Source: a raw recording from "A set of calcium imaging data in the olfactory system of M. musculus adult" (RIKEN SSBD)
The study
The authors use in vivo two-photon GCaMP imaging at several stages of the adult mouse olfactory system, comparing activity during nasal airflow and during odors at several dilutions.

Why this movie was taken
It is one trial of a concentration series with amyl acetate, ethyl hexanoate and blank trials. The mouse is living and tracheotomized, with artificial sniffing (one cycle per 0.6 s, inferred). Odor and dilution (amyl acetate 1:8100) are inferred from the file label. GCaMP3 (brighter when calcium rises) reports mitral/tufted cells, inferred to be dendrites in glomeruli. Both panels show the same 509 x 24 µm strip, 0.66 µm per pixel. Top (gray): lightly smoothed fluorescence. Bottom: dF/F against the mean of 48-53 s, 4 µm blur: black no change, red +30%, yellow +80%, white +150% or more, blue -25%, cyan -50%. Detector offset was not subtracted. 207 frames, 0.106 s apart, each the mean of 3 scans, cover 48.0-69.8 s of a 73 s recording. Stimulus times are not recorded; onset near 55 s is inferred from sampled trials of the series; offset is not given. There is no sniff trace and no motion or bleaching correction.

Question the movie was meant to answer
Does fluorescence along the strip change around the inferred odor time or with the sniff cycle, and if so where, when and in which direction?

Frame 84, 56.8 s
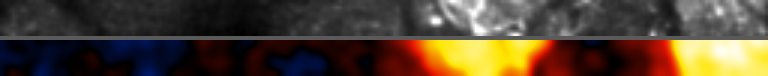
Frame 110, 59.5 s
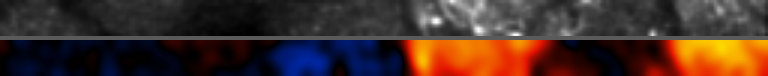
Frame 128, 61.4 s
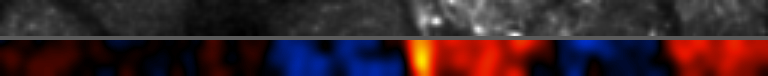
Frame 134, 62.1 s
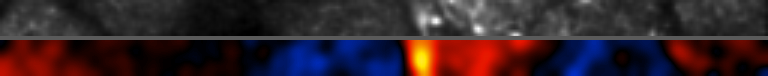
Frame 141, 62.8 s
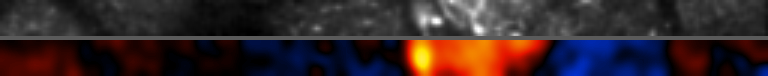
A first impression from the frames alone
A single element integrates slowly and mirrors the neighboring large patch. Frames: it climbs while both strong responders decline, shows little 0.6 s ripple, peaks near 75-80% at about 62.8 s and has faded by about 67 s. Its fall begins around 63-64 s, just as the large patch leaves suppression. The adjacent bright spot does not show the same course, against lateral shift. Inference: it may be a juxtaglomerular or tufted cell body or thick dendrite with slow calcium clearance, or a cell receiving sustained input. It could be an interneuron suppressing the large patch, though the GCaMP3 label is inferred to be mitral/tufted. In the notes, the 1:300 trial kept it high to the end while the patch stayed low, so the pairing occurs in two trials; correlation does not show causation, and both could follow lingering odor.

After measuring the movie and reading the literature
One cell brightens while neighboring glomerulus is silent
In one mouse's smell center, one small cell-like structure brightened slowly after a nearby odor-processing unit had fired briefly and gone quiet, in all three of five trials where that unit fired strongly, but whether one drives the other is untested.

The structure is real and its slow rise repeats in 3 of 5 trials, but what causes it cannot be tested with these files: there is no manipulation, cell marker or receptor-neuron recording, and only one mouse and one element.

It sits between a large glomerulus-like patch (G1) and a second responder, is about 5-8 µm wide, tapers downward, and is dimly visible before odor. In the amyl acetate 1:8100 trial it shows a step at 55 s that its neighbors share, then climbs from about 57.4 s to a peak near 62.6 s and is almost gone by 67 s. It has little sniff ripple of its own. The bright spot beside it does not share the climb, even in the unclipped dF/F panel. Drift, clipping, bleed-through and averaging do not account for it.

Amyl acetate 1:300 and ethyl hexanoate 1:100 evoke the same rise in the same place; the blank and ethyl hexanoate 1:8100 do not. Of six patches, only G1 is strong in exactly the three positive trials. There it fires strongly for about a second, collapses below baseline and loses its sniff ripple.

The climb is detected 0.3-1.0 s after G1's collapse has finished, in 3 of 3 trials and for every fitting window tried. The element is therefore unlikely to start that suppression, against the first reader's suggestion. In the two trials where both switch back, fall and recovery lie within 1 s, but in opposite order; at 1:300 neither has switched by the end of the file.

Three measurements weaken a special link. In ethyl hexanoate 1:8100, G1 lies mildly below baseline for about 4 s in total, still rippling, without any climb. In two trials other patches are as anticorrelated with the element as G1 is. And a left patch also rises slowly in two of the trials. Independent responses to lingering odor therefore remain a serious rival (about 40%), beside a labelled juxtaglomerular cell tied to G1's overload-and-silence state (about 50%). Disinhibition and a glial or perivascular signal are also open. Peripheral adaptation or silencing could explain G1, but is inferred.

Slow-rising mitral cells and glomerular interneurons during long odors are published (PMC4219419), as are opposite slow trends in strong and weak glomerular inputs at high concentration. What is left as new is the timing of one element against one patch; the likely source paper could not be read. This is a new case of a known kind. The decisive test is many repeats at intermediate doses, asking whether the two switch together trial by trial.

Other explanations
1) Independent responses of both to lingering odor with similar thresholds: about 40%. For: dose-dependent duration, opposite order at switch-off, other slow risers (L2). Against: the paired switches with two odors.
2) The element suppresses G1 (first reader's suggestion): about 5% as initiator, since no climb is detected until G1 has already collapsed in 3 of 3 trials (an undetectably small early rise cannot be excluded); about 10% for helping to hold G1 down. Ehx100, where its fall precedes G1's recovery, fits; Aa8100 does not.
3) Disinhibition, the element released when G1 goes quiet: about 15%. For: order at onset. Against: about 4.2 s of mild G1 undershoot in Ehx 1:8100 without a climb.
4) Slow glial or perivascular signal, beside a dark gap: about 15%. For: delayed, non-rhythmic course. Against: +175% amplitude and an M/T-targeted label (itself inferred).
5) Slow calcium clearance alone: about 3%; the signal keeps rising for 5-10 s.
6) Motion, focus, bleed-through or display artefact: about 2%.
Rivals 2 to 4 can overlap the best explanation, so figures do not sum to 100%.

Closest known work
Nearest: PMC4219419 (opened in passages): 15 s odors in mouse bulb; some mitral cells and glomerular-layer interneurons rise and decay slowly or keep increasing, while tufted cells mostly adapt within 3 s. Same: slow rising single-cell response to long odor. Left as new: the timing against one neighboring patch's collapse and recovery (3 of 3 onsets, 2 switch-offs).
PMC8059884 (opened in passages): higher concentration gives stronger adaptation of glutamate input in strong glomeruli and recruits slowly increasing input in weak ones; M/T suppression nearly always accompanied by reduced glutamate. Same: opposite slow trends at high dose. Differs: glomerulus level, no single-element switch in the passages.
PMC5890244 (opened in passages): sister M/T cells give diverse, even opposite responses. Differs: no slow switch locked to tuft silence in the passages.
PMC3578271 (opened in passages): juxtaglomerular ON, OFF and inhibited cells; astrocytes respond to 10 s odors (citing Petzold 2008). Differs: here the rise starts during the odor.
PMC6397951 (opened in passages): onset differences of about 150 ms among juxtaglomerular cells; no respiration-coupled signal in the cell recordings. Differs: here about 2.5 s after the other responders.
PMC4585128 (opened in passages): habituation of glomeruli is peripheral; cites Lecoq 2009 for high-odor adaptation.
PMC7198493 (opened in passages): depolarization-induced silencing of receptor neurons lacking OMP; a possible basis for G1's silence only.
PMC6597857 (opened in passages): inhalation-linked dynamics by cell type.

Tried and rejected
Lateral shift or focus change: spot centroid stable, footprint matches resting structure. Bleed-through from spot or G2: residual survives a regression fitted before 57.2 s. Saturation: none in the element; the spot is partly clipped, so rechecked in dF/F. The 55 s step as part of the response: rejected, a similar step in Ehx 1:8100 ends with G2.
Processing: averaging 3 scans (0.106 s) and the 4 µm blur cannot create a 5-10 s rise at one place; the blur lowers its dF/F. The strip hides where the structure leads and any partner out of view; the excerpt ends at 69.8 s and cuts off the Aa300 switch-off. Offset was not subtracted, so dF/F sizes are approximate; GCaMP3 delays affect both traces and make sub-second order soft.
Uniqueness: in 12 px columns the element is the largest slow riser in all 3 trials, but L2 rises too, so slow rise as such is not unique. Fixed in this version: the earlier statement that G1 in the negative trials neither dips nor loses ripple was too strong. The blank shows a small drift, up to +0.16 after surround subtraction. Its onset in a check is meaningless. Search in a check was refused, so plateau-potential literature was not searched.

